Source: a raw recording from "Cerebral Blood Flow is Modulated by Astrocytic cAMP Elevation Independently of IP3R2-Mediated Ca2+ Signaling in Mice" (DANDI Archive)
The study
The authors ask whether a rise in cAMP in mouse cortical astrocytes, which wrap the brain's blood vessels, changes vessel diameter, and whether that needs calcium release through the IP3 receptor type 2 (IP3R2). Other recordings use a light-activated cAMP-making enzyme, startle or IP3R2 knockouts.

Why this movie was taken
It is one of several whisker-stimulation comparison recordings (30 s, 1 min or 2 min). The mouse is a 17-week female, wild-type for IP3R2, given 30 s of stimulation; the start time is not stored. Somatosensory cortex is seen from above with a one-photon macroscope. Astrocytes express Pink Flamindo, which brightens as cAMP rises; vessels are dark and single cells are not resolved. Left: fluorescence. Right: smoothed change from the first 40 s (mid-grey none, white +2%, black -2%), with each pixel's slow trend removed, so slow lasting changes may be reduced. Blood volume, movement and bleaching also alter brightness; motion was not corrected. There are 160 frames, 4 s apart, from 0 to 636 s, each averaging 10 of every 20 raw frames (5 per second). Scale and whether the mouse was awake are not recorded.

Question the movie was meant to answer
Does astrocyte cAMP signal change around whisker stimulation, and if so when and where?

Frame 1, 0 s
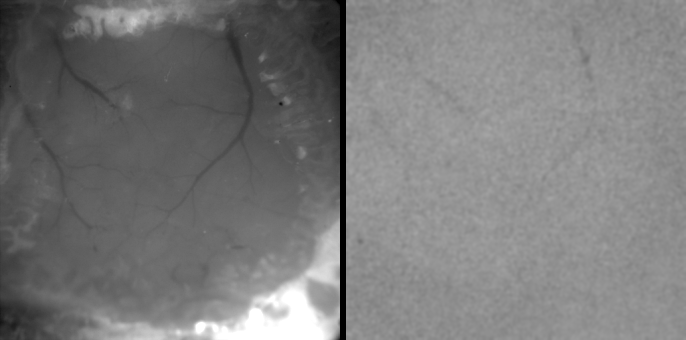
Astrocytes tile this patch of somatosensory cortex and press their endfeet against its vessels, which places them between active neurons and the blood supply. Whisker input normally reaches this cortex through the thalamus; the neurons it excites trigger local dilation and extra blood flow within seconds. Arousal can also recruit noradrenaline across wide areas. From other work, noradrenaline acting on beta receptors raises cAMP in astrocytes, while alpha1 receptors raise their calcium [PMC6981284]. This wild-type mouse keeps IP3R2, so both routes should be available. The stimulus therefore tests whether cAMP rises at all, and whether it rises locally, as a whisker-map response would, or broadly, as arousal would.

The astrocytes show no patch of raised cAMP at the start. Pink Flamindo stands about 0.3% above its own 40 s baseline, but almost evenly, margins included, so this is more likely early bleaching that the detrending did not fully remove than a cAMP signal. The branching surface vessels are dark because haemoglobin absorbs light. Faint dark traces along the larger trunks, about 0.1% below their surroundings, probably reflect slight differences in vessel calibre or blood oxygenation rather than low cAMP.

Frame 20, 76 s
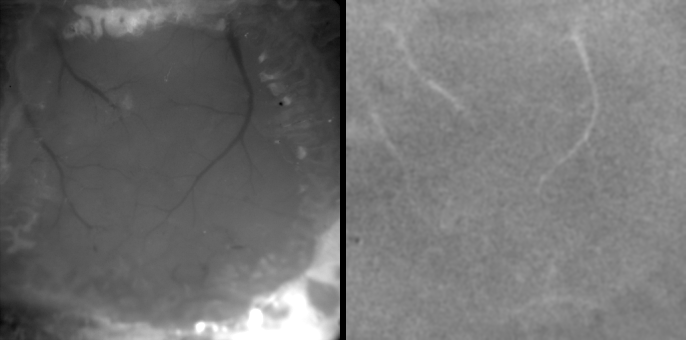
The large vessels and the tissue between them change together at 68 s, and whisker stimulation very probably began just before. Beforehand Pink Flamindo slid evenly from 0.3% above baseline to about 0.2-0.3% below it by 32-64 s, probably through imperfectly removed bleaching. Between 64 and 68 s the trunks brighten sharply, reaching about 0.2-0.3% above their flanks at 68-72 s, while the tissue steps up by about 0.2%; by 76 s the trunks have begun to fade and the tissue is near baseline. Onset is not stored, but four of five companion recordings show the same sudden trunk brightening at 68 s and the fifth a weaker one soon after, which spontaneous activity would not produce.

The brightening sits on the dark vessels themselves, so their blood now absorbs less light: the trunks have narrowed or, if they are veins, carry better-oxygenated blood. The vessel pattern does not move detectably, which makes a brain shift unlikely. No bright halo extends beyond the vessels to suggest endfeet. The tissue step is broad, reaches the margins and shows no whisker-map patch; it arrives faster than astrocyte cAMP usually builds, so at least its first part is probably haemodynamic or optical.

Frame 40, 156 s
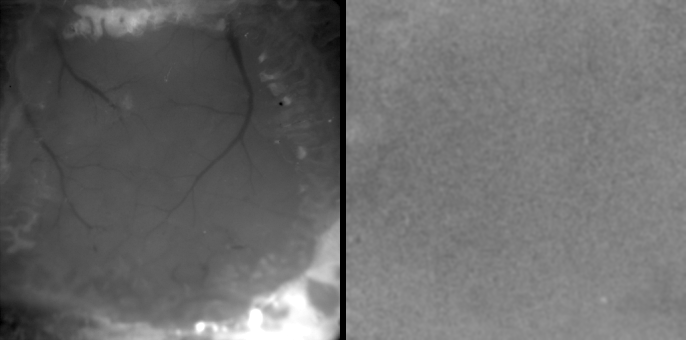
The vessel response fades while a weak, widespread tissue rise peaks and subsides more slowly. The trunks decline from 76 s and are nearly lost by 100 s, about 30 s after they brightened; because they fade over a similar time in companion recordings with longer stimuli, the fade need not mark the stimulus ending. The tissue climbs to about 0.3% above baseline at 88 s, roughly 0.55% above its pre-68 s level, is still 0.1-0.2% up through much of 104-124 s, and is back at baseline by about 140-156 s.

This is the best candidate for an astrocyte cAMP signal. In other work, cAMP driven by prolonged noradrenaline-axon stimulation peaks after about 33 s and outlasts calcium, while a brief air-puff startle gives no detectable cAMP rise [PMC6981284]. A slow rise also follows the same time point on average across six recordings from this set, and in this mouse's 2 min recording it lasts until about 200 s. The rise is nearly equal across the cortex, which suits widespread arousal better than a whisker map, but the margins rise about two-thirds as much. Less blood absorption or a small illumination change could therefore account for most of it. No whisker-map patch or endfoot halo appears, and detrending could hide a slow, lasting cAMP rise.

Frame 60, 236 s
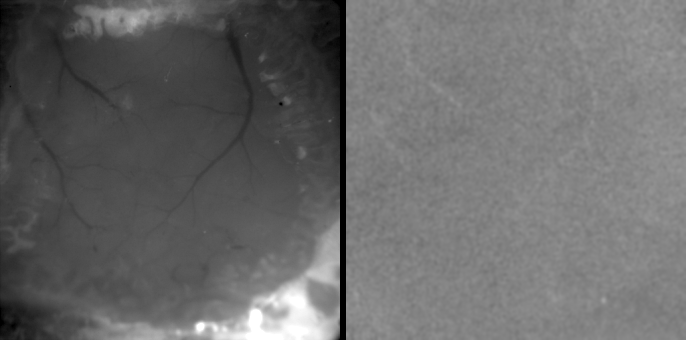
The large vessels fluctuate weakly while the astrocytes show no convincing change in cAMP. The trunks are faintly traced at about 184 s, nearly lost by 208 s, return at 220-224 s, most clearly on the upper left trunk, and are partly faded at 236 s. Pink Flamindo in the tissue between them wanders evenly, dipping by nearly 0.2% at 176-180 s and again at 192 s and rising to about 0.2% above baseline at 212 s before returning near baseline by 224 s. No whisker-map patch appears, and no lasting halo along the vessels points to endfeet.

These episodes probably reflect small spontaneous changes in vessel calibre or blood oxygenation, from vasomotion or drifting arousal, and they are too faint and irregular to give a rhythm. Each is less than half as strong as the sudden brightening at 68 s. The tissue wandering, which also reaches the margins, sets the level of background drift against which the rise at 88 s must be judged: that peak is only a little higher, so its size alone does not make it a response. The tissue peaks at 212 s without clear trunk brightening, so the two signals need not share one cause.

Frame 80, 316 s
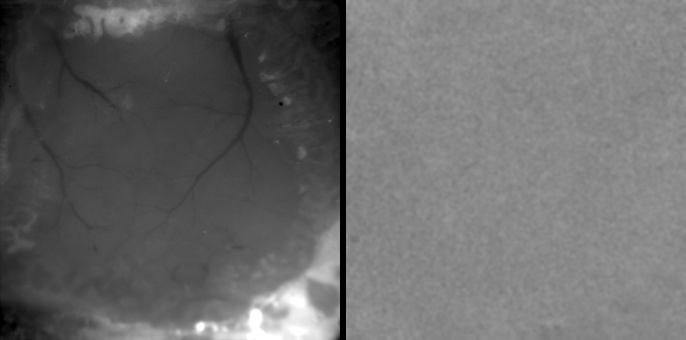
The astrocytes show no cAMP response, and the large vessels stay quiet. Pink Flamindo dips by up to 0.15% across the whole field at about 264-272 s and is 0.1-0.2% above baseline by 308-316 s. Astrocytes answering whisker input through the map should brighten over part of the cortex, but this change is as even over the margins as over cortex. It therefore probably reflects illumination, small blood-volume changes or leftover bleaching rather than cAMP. Such slow drift means that a weak, widespread tissue rise is only persuasive when something else marks it, as the sudden change in the trunks marked the one that began at 68 s.

The trunks brighten only faintly, at 276 s on the upper left trunk and at about 304-312 s on both upper trunks, and are lost by 316 s. This fits small fluctuations in calibre or oxygenation continuing at low amplitude. No halo beside the vessels suggests an endfoot response, though a slow, lasting cAMP change could still have been removed by detrending.

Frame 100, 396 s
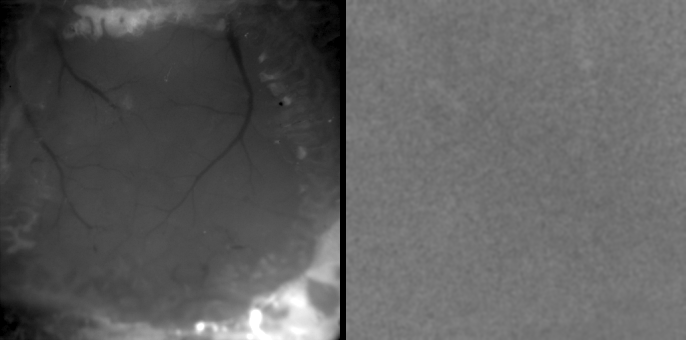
The astrocytes show no cAMP rise that outlasts the background drift. Pink Flamindo is 0.1-0.25% above baseline at 320-328 s, drops to baseline at 332 s and wavers there, then dims by about 0.3% between 392 and 396 s. This dip covers the margins almost as strongly as the cortex and happens within 4 s, so a brief change in illumination or blood absorption is likelier than a fall in cAMP, and a single frame cannot show whether it lasts.

The large trunks are faintly traced at 324 s, most clearly along the upper right trunk and its lower continuation, together with the raised tissue. Afterwards they stay quiet, with only weak stretches on the upper trunks that barely exceed the noise, including at 396 s. The 324 s episode is about a third as strong as the one at 68 s and probably reflects another small spontaneous change in calibre or oxygenation. No whisker-map patch or endfoot halo appears.

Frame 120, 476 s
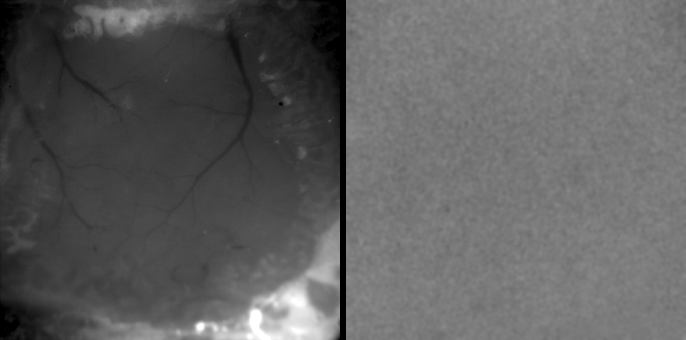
The vessels go through another weak fluctuation, and the astrocytes again show no cAMP rise. The dip at 396 s has already gone at 400 s, but the tissue then sinks more slowly, reaching about 0.25% below baseline at 416-420 s and recovering to baseline by about 432-436 s. It drops again to about 0.2% below at 448 s and is 0.1% below at 476 s. The upper right trunk is slightly brighter than usual through about 416-444 s, and the left trunk joins it faintly at 436-444 s. These traces vanish at 448 s, return faintly at 452 s and are gone by 472 s.

A slow dip in which trunks look brighter than the tissue could mean slightly more blood in the small vessels while the large ones carry less or better-oxygenated blood. The margins dim too, however, so illumination drift may account for much of it. Astrocyte cAMP usually builds and clears over tens of seconds [PMC6981284], so a drop and recovery within 8 s, as at 448 s, is not a cAMP change. No whisker-map patch or endfoot halo appears.

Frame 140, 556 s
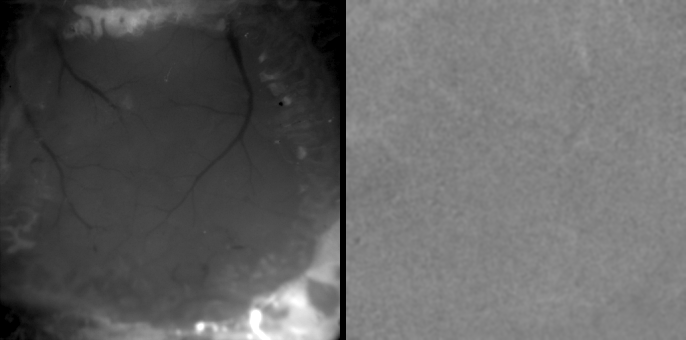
The large vessels go through their clearest fluctuation since the one at 68 s, and the astrocytes again show no lasting cAMP rise. At 504 s the upper right and upper left trunks brighten together to about half the 68 s level, with a fainter trace on the left trunk. They remain partly raised at 512 s and are gone by 516 s, when Pink Flamindo is about 0.15% up across the field, margins included; by 524-528 s it has fallen back.

With stimulation very probably near 68 s and only 30 s long, this episode is almost certainly spontaneous, perhaps from brief arousal altering vessel calibre or oxygenation. The brain shows no displacement at 504 s, so movement is an unlikely cause. The episode shows that such vessel changes can occur without whisker stimulation, though more weakly and with a much smaller and shorter tissue rise than followed 68 s. Bright stretches on the upper trunks at 540-548 s, clearest on the upper left one at 544 s, are mostly faded by 556 s. No whisker-map patch or endfoot halo appears, though a weak, brief cAMP contribution to the tissue signal cannot be excluded.

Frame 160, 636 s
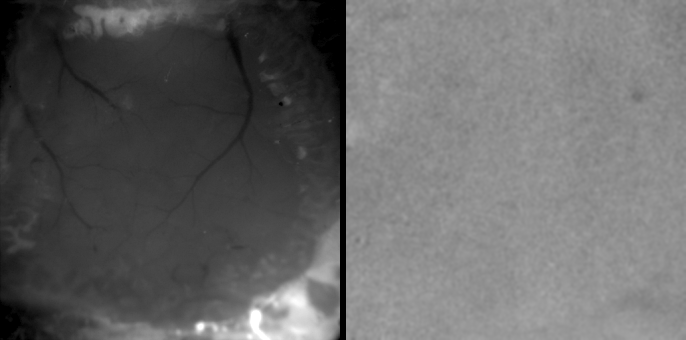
The astrocytes end the recording without a further convincing cAMP response, while the large vessels go through one more faint fluctuation. Pink Flamindo stays within 0.1% of baseline from 560 to 608 s. At 596 s the upper right and upper left trunks are faintly traced together, probably through a small change in calibre or blood oxygenation, and they are essentially lost by 608 s.

The tissue then brightens gradually to about 0.2% above baseline at 636 s. A slow cAMP rise could look like this, but the change is broad, reaches the margins and has no whisker-map patch or endfoot halo. Imperfect detrending at the end of the record, illumination drift or less blood absorption is at least as likely, and its duration is unknown.

Overall, the movie shows one sudden event, at 68 s, which companion recordings mark as the likely start of whisker stimulation: the large vessels brighten and a weak, even tissue rise follows, peaking at 88 s. Later vessel fluctuations are weaker and probably spontaneous. Whether the tissue rise contains astrocyte cAMP cannot be settled without separating blood and illumination effects, and a slow, lasting response could have been removed by detrending.

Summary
Astrocytes link neurons to vessels through their endfeet. From other work, noradrenaline acting on their beta receptors can raise cAMP [PMC6981284], whereas whisker-evoked neuronal activity dilates local vessels within seconds. The main event here begins at 68 s. The large trunks brighten sharply, to 0.2-0.3% above their flanks, and fade by about 100 s. The tissue steps up with them, peaks about 0.3% above baseline at 88 s and returns by about 140-156 s. The trunks must absorb less light, through narrowing or better-oxygenated blood; the brain does not shift detectably. The tissue rise is nearly equal across the cortex and about two-thirds as large at the margins.

Later changes are weaker and probably spontaneous. Trunks are faintly traced at 184 s, 220-224 s, 324 s, 416-444 s, 544 s and 596 s, and reach about half the 68 s strength at 504 s. The tissue drifts by up to about 0.25%, for example up at 212 s and 328 s, down at 416-420 s and up at 636 s, with the margins following. The unprocessed fluorescence falls by about a fifth over the recording, probably mainly by bleaching.

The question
Partly answered. Stimulus onset is not stored, but four of five companion recordings show the same sudden trunk brightening at 68 s and the fifth a weaker one soon after. In both 2 min recordings the trunks turn darker at about 188 s, two minutes later. Stimulation therefore very probably began at about 64-68 s. Pink Flamindo brightness does rise then, weakly and everywhere, with no whisker-map patch or endfoot halo. Averaged over six recordings, the rise is more than twice as large as any change at other times. Whether it is astrocyte cAMP remains open. Its peak after about 20 s and slower decay would fit cAMP driven by widespread noradrenaline, but the rise at the margins and the matching vessel change mean that blood absorption or illumination could explain most of it. In a single recording its height barely exceeds later drift, and detrending may hide a slow, lasting cAMP rise.

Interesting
1. Trunks and tissue change together at 68 s, but the tissue keeps rising until 88 s as the trunks fade. A quick blood signal may be followed by a slower one, either small-vessel or astrocyte cAMP. Confidence that the time courses differ is moderate, low about the cause. A cAMP-insensitive reporter, pupil tracking and beta-receptor blockade would separate these.

2. In this mouse's 2 min recording the tissue stays raised until about 200 s, so the signal may last as long as the stimulus. Confidence is moderate for the timing, low for cAMP, since that recording also drifts upward late. Repeated trials with known onset and two-wavelength reflectance imaging would test it.

3. Recordings that appear to come from one other mouse show a local dim patch during stimulation, as extra blood over the whisker map would produce, but this mouse shows none. The window may miss the active area, or the response may be mostly arousal. Confidence in the difference is moderate. Mapping the whisker area by intrinsic imaging, and identifying arteries and veins, would show which.

